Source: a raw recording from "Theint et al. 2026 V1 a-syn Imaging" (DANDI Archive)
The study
Lewy body dementias involve alpha-synuclein aggregates in cortical neurons and impaired visual perception. Thy1-jRGECO1a mice were injected in primary visual cortex (V1) with alpha-synuclein pre-formed fibrils, which seed aggregates, or a control solution, then imaged awake through a cranial window over the following months, to ask how this pathology affects spontaneous and visually evoked activity.

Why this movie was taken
It is one of many recordings, of spontaneous activity in an awake head-fixed mouse facing a black screen, 2 months after injection. The file does not say whether this mouse got fibrils or control. Upper layers of V1; no stimulus is given. jRGECO1a (red calcium indicator, shown in grey) brightens in neurons and their processes when they fire; it does not report aggregates. Left: fluorescence. Right: the same field as dF/F above each pixel's 30th percentile, 0% black to +121% white, smoothed, dim pixels damped; faint flickering grain is photon noise. Pixels 1.1 µm. 150 frames, 0.4 s apart (four 10 Hz raw frames averaged), 0 to 59.6 s, excerpted from 3000 raw frames. Rigidly aligned; motion in depth remains, and bleaching is uncorrected. It was not chosen for content and may be uneventful.

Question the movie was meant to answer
Without visual stimulation, which cells in this field change in calcium signal, when, how often, and separately or together?

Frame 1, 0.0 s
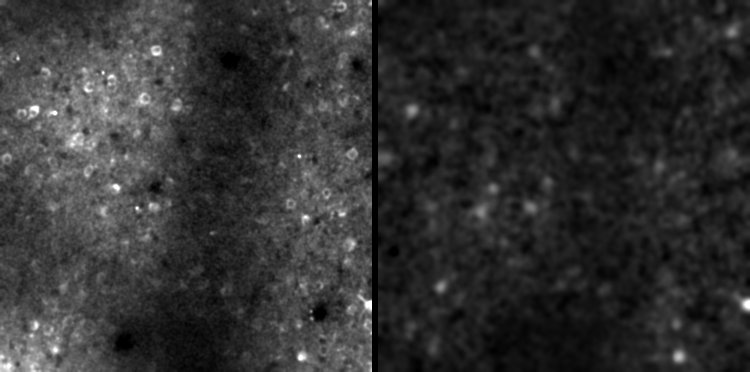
This is a patch of upper-layer V1 in an awake mouse, where excitatory neurons, mostly pyramidal cells given the Thy1 promoter, carry jRGECO1a. Many somata appear as rings because the indicator fills the cytoplasm and is largely kept out of the nucleus; the haze between them is neuropil, the mesh of dendrites and axons. Round dark holes are probably vessels cut across, and the broad dim band is probably the shadow of a vessel nearer the surface, so silence there is weak evidence of inactivity. Small, intense spots may be indicator trapped in lysosomes, known for jRGECO1a [PMC4846379], and need not mean firing.

When a neuron spikes, voltage-gated channels admit calcium and the indicator brightens quickly. In V1 of anaesthetised Thy1-jRGECO1a mice it loses half its signal in roughly 0.11–0.18 s [PMC6181368], so a signal lasting much longer probably means continued spiking. With only a black screen, firing should come mainly from recurrent cortical input and arousal state.

At this moment the neuropil as a whole is raised, about 14% above its own baseline, and a few scattered cells stand out from it; a soma at the field's edge, with a process attached, is the brightest. Shared input could lift the whole patch, but one frame cannot separate that from focus or light, and uncorrected bleaching slightly inflates early values.

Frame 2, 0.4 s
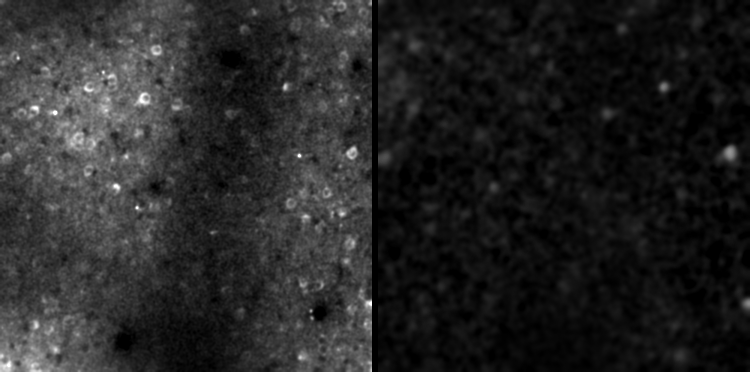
Neuropil calcium drops by more than half within 0.4 s, from about 14% to 6% above baseline, and most of the modestly raised cells fall with it. That speed is within reach of jRGECO1a in Thy1 mice, whose signal halves in under 0.2 s [PMC6181368], and the rings keep almost the same contrast, so a brief shared input now ending is a real possibility. A small shift in depth may add to it, because the pattern of somata in view also changes a little.

Against this general fall, a ring-shaped soma near the field's side edge, already visible at 0.0 s, brightens clearly while its neighbours do not, so it is the best candidate for new firing. A smaller cell between it and the dim band also brightens, though it was barely visible before, so refocusing could contribute. The edge soma with a process dims but stays elevated, consistent with calcium being cleared or with weaker continued spiking.

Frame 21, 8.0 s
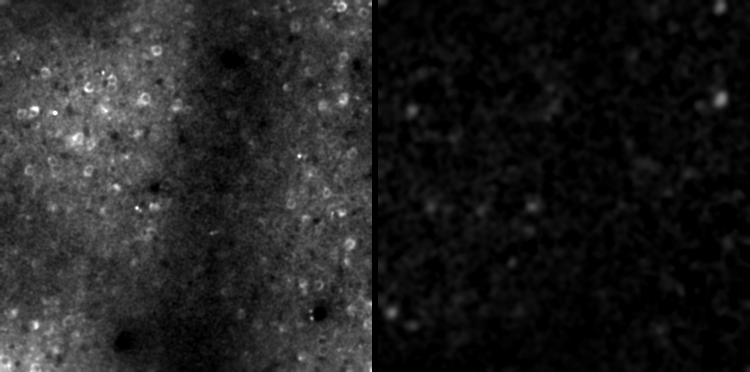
Firing stays sparse, with different neurons active at different moments, and several produce full bursts. Two somata near the side edge across the dim band peak together at 0.8 s, about 60 µm apart: the ring favoured at 0.4 s reaches about twice its baseline, and the other rises further. Both fall to about half by 1.2 s, as expected for calcium clearance. A soma at the opposite field edge flares at 2.8 s and is back near baseline by 4.0 s. The longest activity is in a ring near the corner across the band, which peaks at 5.2 s, dips, peaks again at 6.0 s and fades by 6.8 s; its ring is in view throughout, so repeated spiking is likely.

Neuropil sinks to baseline at 4.0–4.4 s and is raised again from 5.2 to 7.6 s, through lost and renewed shared input or a depth shift. The side-edge ring is raised again at 6.0–7.2 s, and its partner weakly at 6.4 s and now, so both probably fire more than once. A soma beside a small, probable vessel is active at 6.4–7.6 s, and two cells toward the lower corner on the brighter side peak at 7.6 s.

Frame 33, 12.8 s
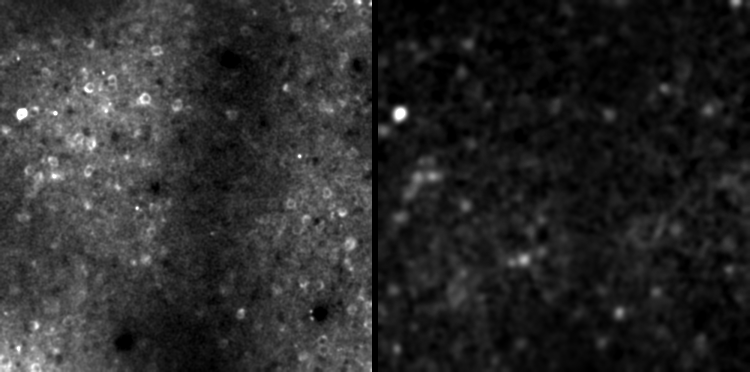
Two pyramidal neurons on the same side of the dim band, about 80 µm apart, give strong transients one after the other. A ring-shaped soma flares at 12.0 s, with a short stretch of probable dendrite lighting up beside it, and is close to baseline by 12.8 s; its ring is in view before and after. A second soma, nearer the side edge, shows no rise at 12.0 s, begins at 12.4 s and is now at the top of the dF/F scale, while most cells around it change far less. Depth motion alone would not easily produce such isolated jumps, so each probably fired a short burst, followed in the first by calcium clearance.

Briefer rises occur elsewhere. Across the band, a soma is active from 8.8 s and peaks at 9.2 s. At 9.6 s four or more cells along the field's margins rise together, including the edge soma that flared at 2.8 s, which is probably firing again; the strongest lies on the lower edge, where little of it can be seen. A ring near the upper side edge follows at 10.8 s.

Now an elongated cluster and parts of the neuropil are modestly raised together. Because the pattern of rings in view also changes, a depth shift explains this at least as well as shared input.

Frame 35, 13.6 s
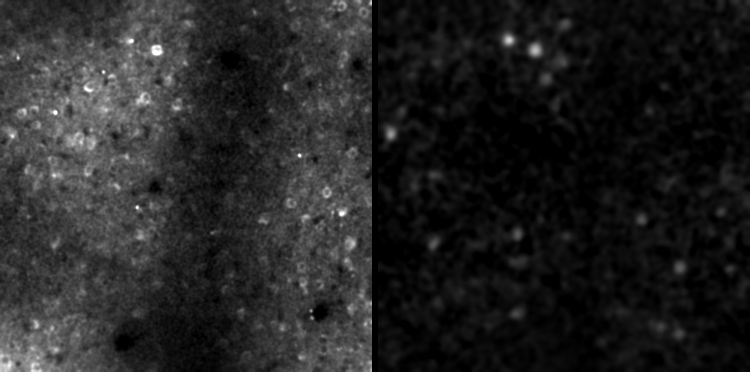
Firing passes to another cell rather than spreading: as the saturating soma near the side edge clears its calcium, a ring-shaped pyramidal neuron close to the dim band starts its own transient. The first soma fades partly by 13.2 s and is near baseline now, with its dim ring still visible. Losing most of its signal within 0.8 s fits jRGECO1a in Thy1 mice, so a real burst followed by clearance is the simplest reading. The second neuron was already a clear ring at 12.8 s. It rises at 13.2 s and again by 13.6 s, while the neuropil around it falls, so calcium entry is the likeliest cause.

A small, compact spot beside it appears only now. It could be a coactive neighbour, but was not distinct before, so refocusing is equally plausible; the same doubt applies to a soma rising at the side edge. The elongated cluster fades as neuropil dims and several rings weaken, again favouring depth motion over shared input.

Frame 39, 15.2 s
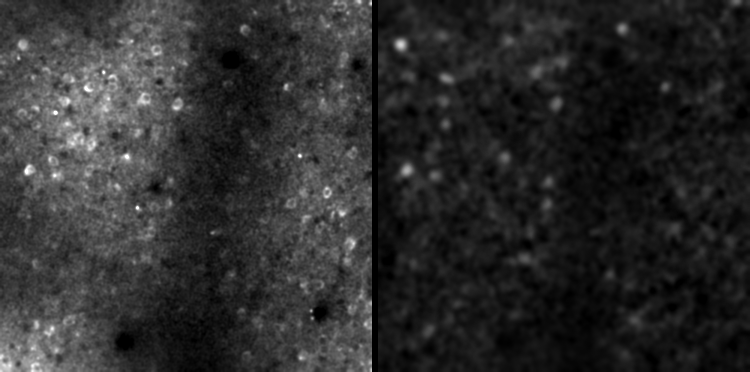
Neurons that have already fired begin to fire again. The ring-shaped soma amid the brighter-side cells that flared at 12.0 s flares a second time at 14.0 s, fades by 14.4 s and is near baseline at 14.8 s with its ring still visible, so two brief bursts about 2 s apart, each followed by calcium clearance, fit well. A dim ring nearer the side edge brightens clearly now; it is the edge soma that also rose at 2.8 and 9.6 s, so this is probably its third burst. A ring bordering the dim band rises more gradually from 14.0 s.

The neuron close to the dim band that was active at 13.6 s drops at 14.0 s, rebounds at 14.4 s, then fades. That could be a second burst, though a depth shift may have shaped it.

Neuropil rises broadly at 14.8–15.2 s, to about 10% above baseline, perhaps from shared input. However, a probable vessel's hole sharpens and a soma near the upper side edge stands out after being indistinct, so refocusing remains at least as likely.

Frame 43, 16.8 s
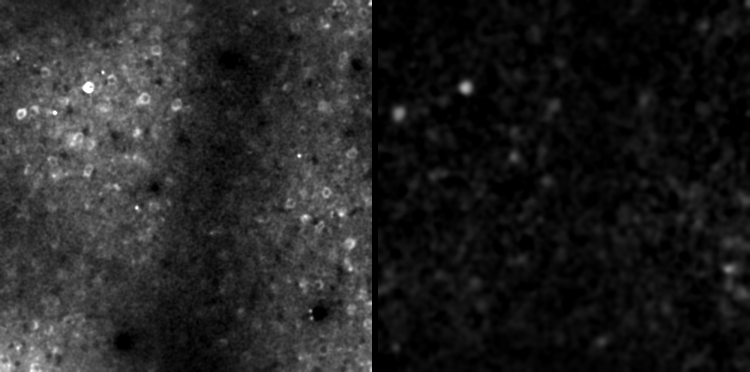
The pair of neurons that fired in turn at 12.0 and 12.8 s repeats the sequence, now with overlapping transients. The ring-shaped soma among the brighter-side cells, which also fired at 14.0 s, jumps to the top of the dF/F scale at 16.0 s, holds through 16.4 s and is only slowly fading now. Because the indicator would lose most of its signal between samples, that plateau means spiking over at least several hundred milliseconds. The ring nearer the side edge, which saturated at 12.8 s, rises at 16.4 s and stays raised while the neuropil falls, so it is probably spiking too. Two repeats could reflect a shared drive or chance.

A soma across the dim band, active at 8.8–9.2 s, flares again at 16.0 s and fades by 16.8 s. It is only faint at rest, so refocusing may contribute. Another soma, on the brighter side, flares for a single sample at 15.6 s.

The soma near the upper side edge that stood out at 15.2 s is gone by 16.0 s, and neuropil falls from about 10% to 4% above baseline within the last 0.4 s; depth motion could explain both, and waning shared input the second.

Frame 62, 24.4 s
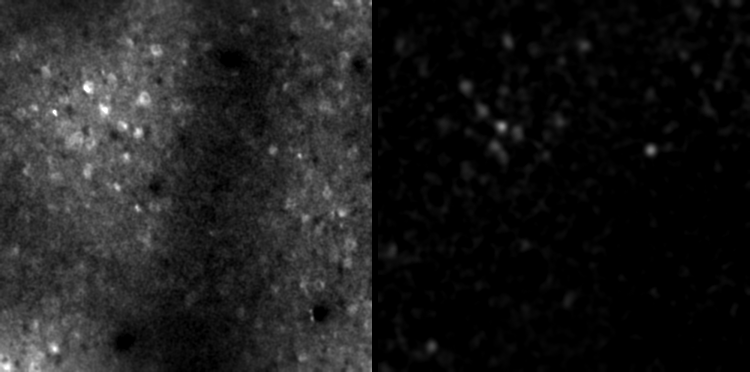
Firing becomes stronger and then nearly stops, with single pyramidal neurons bursting repeatedly. The ring close to the dim band, active earlier at 13.6 s, is modestly raised at 17.6–18.4 s, saturates at 20.4–20.8 s, is near baseline by 22.0 s and peaks again at 23.6 s. Its ring stays visible between rises, so separate bursts with calcium clearance between them are likely.

The largest transient is across the band: a faintly ringed soma climbs from 18.4 s, reaches about 2.7 times its baseline at 18.8 s and decays until 20.0 s. A corner soma on the same side is saturated over 18.8–19.6 s and still high at 20.4 s, so it probably keeps spiking for well over a second. Several cells are therefore active together around 18.8–19.2 s, which chance, shared input or refocusing could produce.

Neuropil rises broadly at 18.0 s with rings sharp, and again at 20.4 s. It then sits at baseline, lowest at 22.8 s, while the rings are as sharp as ever, so a real lull in input is more plausible there than lost focus. At 24.4 s many rings blur as an elongated group brightens, favouring depth motion for that change.

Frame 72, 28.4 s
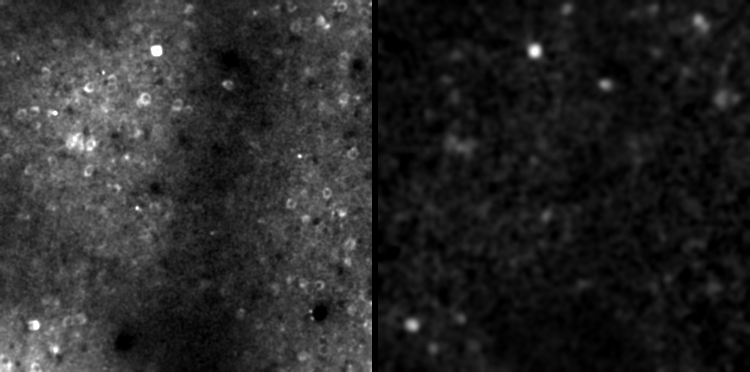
Firing stays sparse over a weak neuropil signal that comes and goes. Neuropil is low at 25.2–25.6 s, modestly raised from 26.0 to 27.6 s, back at baseline at 28.0 s and rising sharply now, while the rings stay clear throughout. Shared synaptic input, perhaps arousal-linked, is therefore plausible, with some residual depth motion.

The clearest burst is in the pyramidal neuron close to the dim band that also fired at 20.4–20.8 and 23.6 s. It is a plain ring until 28.0 s and now at the top of the dF/F scale, so it keeps returning to firing every few seconds. Across the band, the corner soma that held a plateau at 18.8–19.6 s flares at 27.2 s, is still high at 27.6 s and is near baseline now with its ring visible, as expected for renewed spiking followed by clearance. The neuron near the side edge that fired at 12.8 and 16.4 s fires again at 26.0 s.

A soma inside the dim band is weakly raised from 26.8 s and strongly now; it is faint at rest, so refocusing may contribute. A cell toward the opposite corner is raised at 25.6–26.4 s, falls back, and rises again now.

The elongated group bright at 24.4 s had faded by 25.2 s as rings reappeared, further supporting depth motion there.

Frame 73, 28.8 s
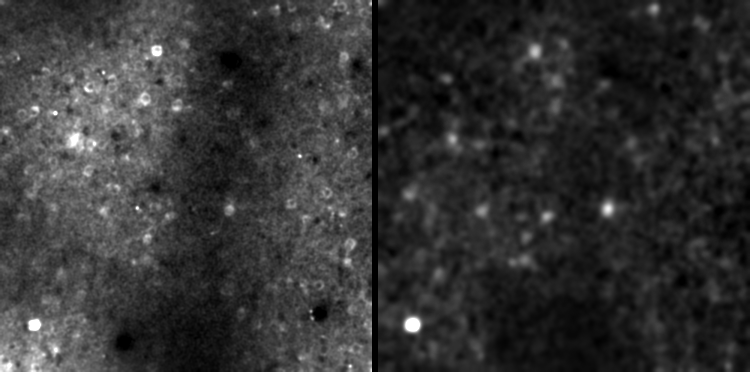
Shared signal and single-cell firing surge together: neuropil reaches about 14% above baseline, the strongest field-wide rise since the start. The corner neuron on the brighter side reaches the top of the dF/F scale in what is probably its second burst, since its earlier rise at 25.6–26.4 s had faded by 26.8 s and the new one began only at 28.4 s. The neuron that peaked at 28.4 s has partly faded with its ring intact, as expected for clearance after a burst.

Several small somata on the brighter side rise with the neuropil, and one inside the dim band jumps to about twice its baseline. A common input could recruit them, but most were indistinct 0.4 s ago, a probable vessel's hole sharpens and some rings across the band blur, so a depth shift probably adds to the surge. The other soma inside the band, bright at 28.4 s, loses more than half its signal. That is an ordinary rate for jRGECO1a in Thy1 mice, so it may have fired a single short burst.

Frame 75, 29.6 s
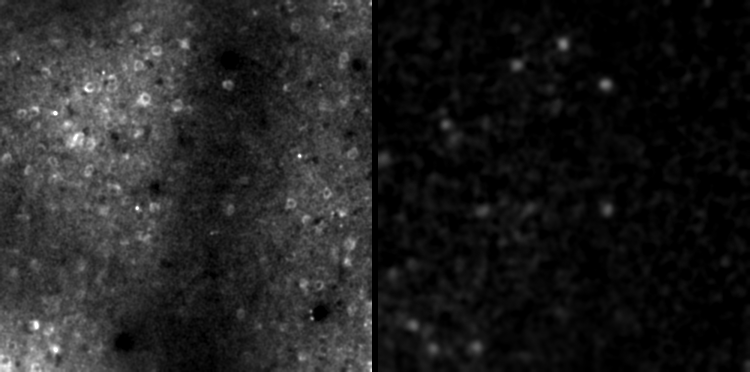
The surge of shared signal ends within 0.8 s, and the neurons it accompanied run down at their own rates. Neuropil falls from about 14% to 4% above baseline. The corner neuron is still near the top of the dF/F scale at 29.2 s and clearly fainter now, with its soma visible, so it probably spiked for another few hundred milliseconds before clearance took over. The neuron that peaked at 28.4 s is back near baseline with its ring intact. The soma that lit up inside the dim band climbs further at 29.2 s and is about half faded now, a time course that fits a real transient.

Firing continues in single cells. A soma at the band's margin flares at 29.2 s and is already fading. The other soma inside the band, bright at 28.4 s and faint at 29.2 s, brightens again now, so it probably fires a second burst. Most small somata raised at 28.8 s have faded as many rings sharpen, so refocusing, waning shared input, or both could explain the quieter neuropil.

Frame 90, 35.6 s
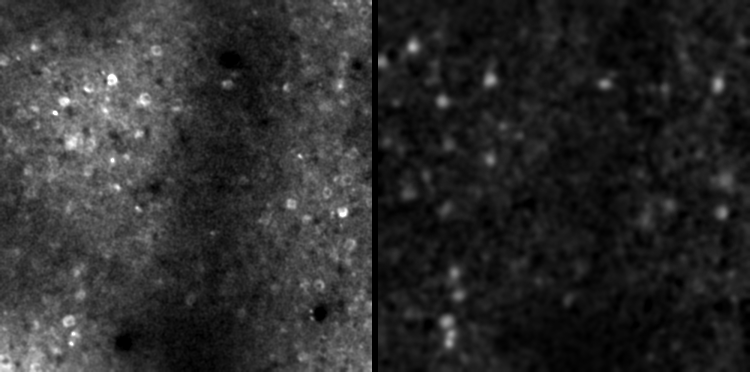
One pyramidal neuron toward the lower corner on the brighter side produces the strongest and longest activity so far. Its ring appears at 30.8 s, saturates at 31.2–32.0 s, falls to roughly half at 32.8–33.6 s, saturates again at 34.0–35.2 s and is dropping now with its ring exposed. Since jRGECO1a clears within a few tenths of a second in Thy1 mice, calcium raised for over 4 s means the cell keeps spiking, in two intense bouts with weaker firing between. It was indistinct at 30.4 s and the focal plane drifts over these seconds, so refocusing may set how bright it looks, but is unlikely to explain both peaks.

Neuropil is raised briefly at 30.8 s, quiet until 33.6 s, raised at 34.4 s, back at baseline at 34.8–35.2 s and raised again now, so the shared signal comes in short pulses. Somata are stretched at 34.4 s, showing brain movement; the animal probably moved, and arousal-linked input could accompany it. A ring among the brighter-side cells rises at 34.4 s and again now, and another across the band rises now, so both probably spike. A row of small cells beside the bursting neuron appears only now, making refocusing as plausible as shared firing.

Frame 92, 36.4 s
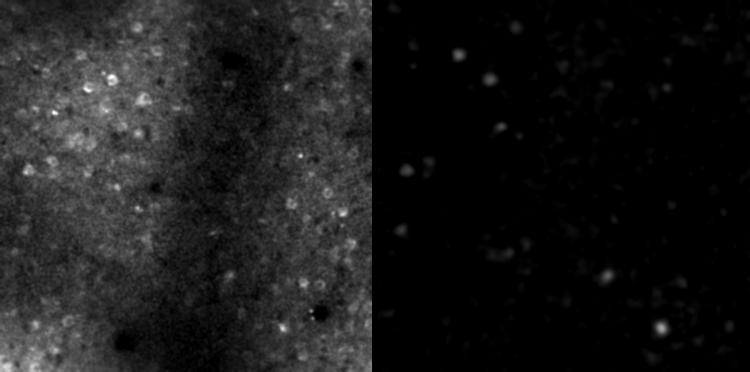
Firing continues in a few neurons, but the sudden field-wide loss of signal now is probably not simply the network falling silent. Neuropil falls from about 10% above baseline to baseline within 0.4 s. That is not in itself too fast for jRGECO1a in Thy1 mice, and neuropil activity in V1 is known to be coherent over hundreds of micrometres [PMC5519560]. However, the contrast of rings across the field, including cells that are not active, drops by about a fifth at the same moment, so a loss of collected light or a depth shift probably adds to any real fall in input. It makes any cell's dF/F read low.

The clearest burst is in a ring-shaped pyramidal neuron on the brighter side of the dim band. It is moderately raised at 35.6 s, saturates at 36.0 s and is partly faded now. A soma near the vessel across the band, faint at 36.0 s, brightens against the general drop, so spiking is plausible there, with refocusing possible.

The corner neuron that fired for over 4 s is near baseline by 36.0 s with its ring intact. The row of small cells beside it vanishes at the same time, favouring refocusing over shared firing.

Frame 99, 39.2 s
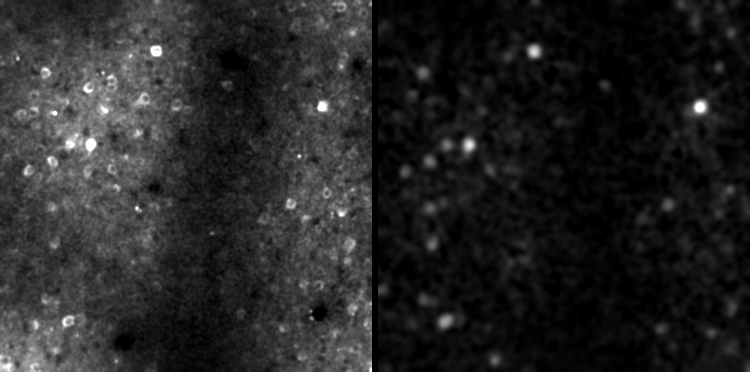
Activity grows more clustered, with two moments at which several neurons fire together. At 37.2 s about eight cells are raised at once, including two rings near the top of the brighter side and the side edge, a soma inside the dim band that reaches about 2.5 times its baseline, and one near the edge across the band. At 39.2 s a similar number rise: a ring amid the brighter-side cells, the neuron close to the band that has burst repeatedly, the corner neuron that fired for over 4 s, and a soma across the band last active at 16.0 s. Neuropil is only weakly raised on both occasions, so shared input to a subset, or chance, is plausible.

The soma near the side edge holds its peak from 37.2 to 38.0 s and fades over the next second, too slowly for clearance alone, so it probably goes on spiking. Its close neighbour follows more weakly. The corner neuron fires at 37.6 s and again now.

The soma near the vessel climbs to a peak at 36.8 s and fades by 37.6 s, a smooth course that fits a burst, though it is hardly visible at rest. Neuropil stays low at 36.8 s and recovers partly by 37.2 s.

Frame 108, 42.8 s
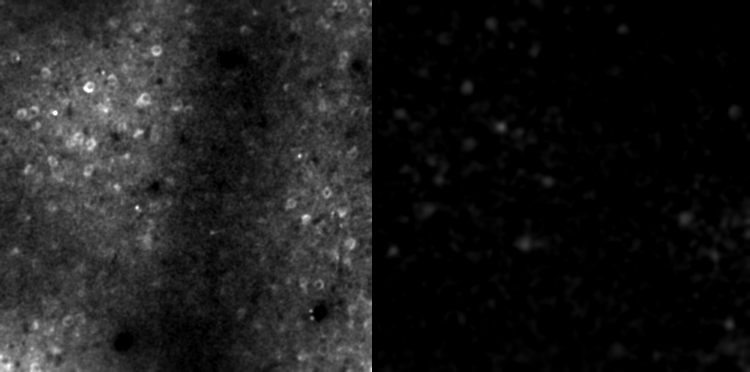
The joint activity climbs to its highest point at 39.6 s, when about eleven cells are raised at once, three of them saturated: the neuron close to the dim band, the ring that fired at 12.0, 14.0 and 16.0 s, and the corner soma across the band. Neuropil is raised too, so shared input is plausible, although many rings shift in sharpness at that moment and depth motion may enlarge the group.

Two neighbours near the side edge, about 30 µm apart, then fire in turn. The one that followed weakly at 37.6 s now leads, at the top of the dF/F scale at 40.4–40.8 s; its partner, which led before, saturates at 41.6–42.0 s. Both rings stay visible and are fading or near baseline now. The order has reversed, so neither simply drives the other.

Of the cells that peaked at 39.2 s, the neuron close to the band stays high through 40.4 s and bursts again at 42.0 s. The ring amid the brighter-side cells fades and fires again at 42.4 s. The cell across the band clears by 40.0 s and is faint as before, an ordinary course for a short burst.

Neuropil and several active somata drop within the last 0.4 s with rings sharp, so waning input is as plausible as light loss.

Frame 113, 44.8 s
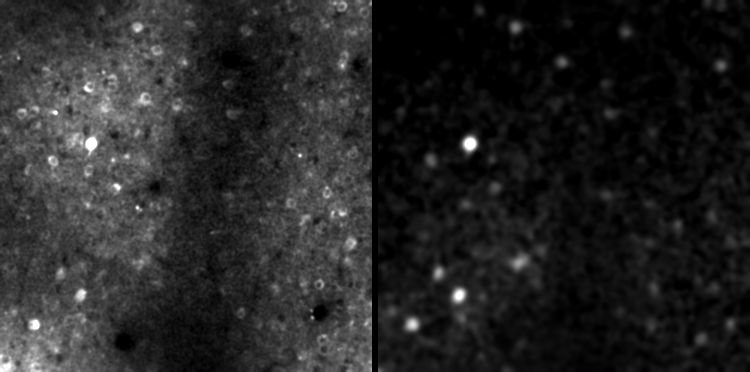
The network moves from a lull to stronger, more clustered activity. Neuropil stays low through 43.2 s and recovers only gradually by 44.0 s while the rings are sharp, so a real dip in shared input is plausible, though a sustained depth shift could look the same. One compact soma among the brighter-side cells is bright at 43.2–43.6 s and nearly gone by 44.0 s; it is indistinct between such flashes, so refocusing may contribute.

The clearest burst is in the pyramidal neuron amid the brighter-side cells that also fired at 39.2 and 42.4 s. A clear ring at 42.8 s, it is slightly raised at 44.4 s and now at the top of the dF/F scale, with a short stretch of probable dendrite visible, so it is bursting every few seconds. Toward the corner on that side, one soma climbs from 44.0 s to saturation, the corner neuron that fired at 28.8 s joins it, and a fainter cell nearby rises too, while local neuropil rises. Shared input could recruit them together, but some of these cells were faint or indistinct, new rings appear inside the dim band and some brighter-side rings blur, so a depth shift probably exaggerates the synchrony.

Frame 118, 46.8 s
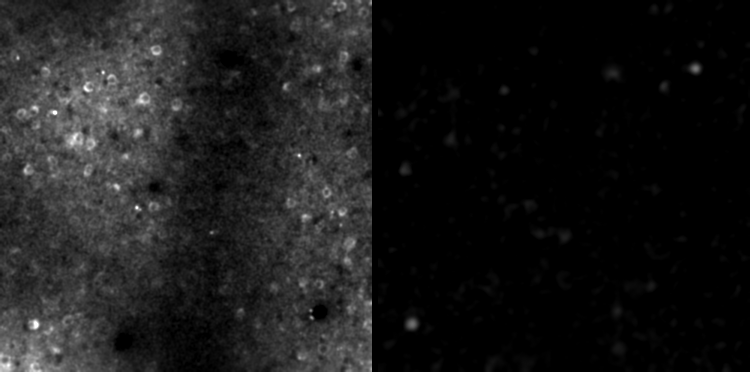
The cluster near the corner comes apart as its neurons follow different time courses, so shared input at 44.8 s need not mean sustained joint firing. One corner soma is saturated at 44.8 s and nearly at baseline by 45.6 s, just as its neighbour nearer the edge reaches its own peak. That neighbour stays raised for about 2 s, far longer than jRGECO1a needs to clear in Thy1 mice, so it probably keeps spiking. The saturated pyramidal neuron among the brighter-side cells fades over more than a second with its ring exposed, also slower than the indicator alone, so its firing probably tapers off rather than stopping at once.

Weaker rises follow elsewhere: a ring near the side edge at 46.0 s, then at 46.4 s a ring beside a probable vessel and a soma in the lower dim band. The last was faintly visible beforehand, so a brief burst is plausible.

Neuropil then falls to baseline field-wide within 0.4 s, and the contrast of the rings that remain falls by a similar tenth, as at 36.4 s. A depth shift or light loss is therefore likely to add to any real fall in input, and it exaggerates these final declines.

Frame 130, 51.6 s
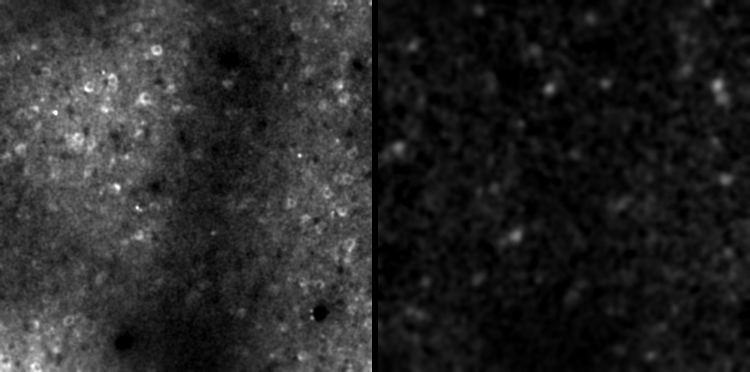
Single neurons keep firing in turn while shared neuropil calcium stays low for about 4 s, apart from a brief rise at 48.8 s, so a real lull in input is plausible, though a sustained depth shift could look the same. A soma on the brighter side of the dim band flares at 47.6 s, a ring near the band at 48.4 s, and a corner soma across it at 49.2 s; these rises are modest, and brief spiking is the likeliest cause.

The strongest burst is in the corner neuron that fired for over 4 s from 31.2 s. A dim ring at 49.2 s, it saturates by 49.6 s, holds through 50.4 s, is partly faded by 50.8 s and is near baseline now with its ring intact. A plateau of 0.8 s or more means continued spiking, so this cell again fires long rather than brief bursts. A few brighter-side cells rise with it at 50.0 s, so shared input may have recruited them.

Somata are stretched at 50.8 s, so the animal probably moved. Neuropil then rises field-wide to about 7% above baseline at 51.2–51.6 s, as around 34.4 s, perhaps through arousal; depth or light changes remain equally plausible.

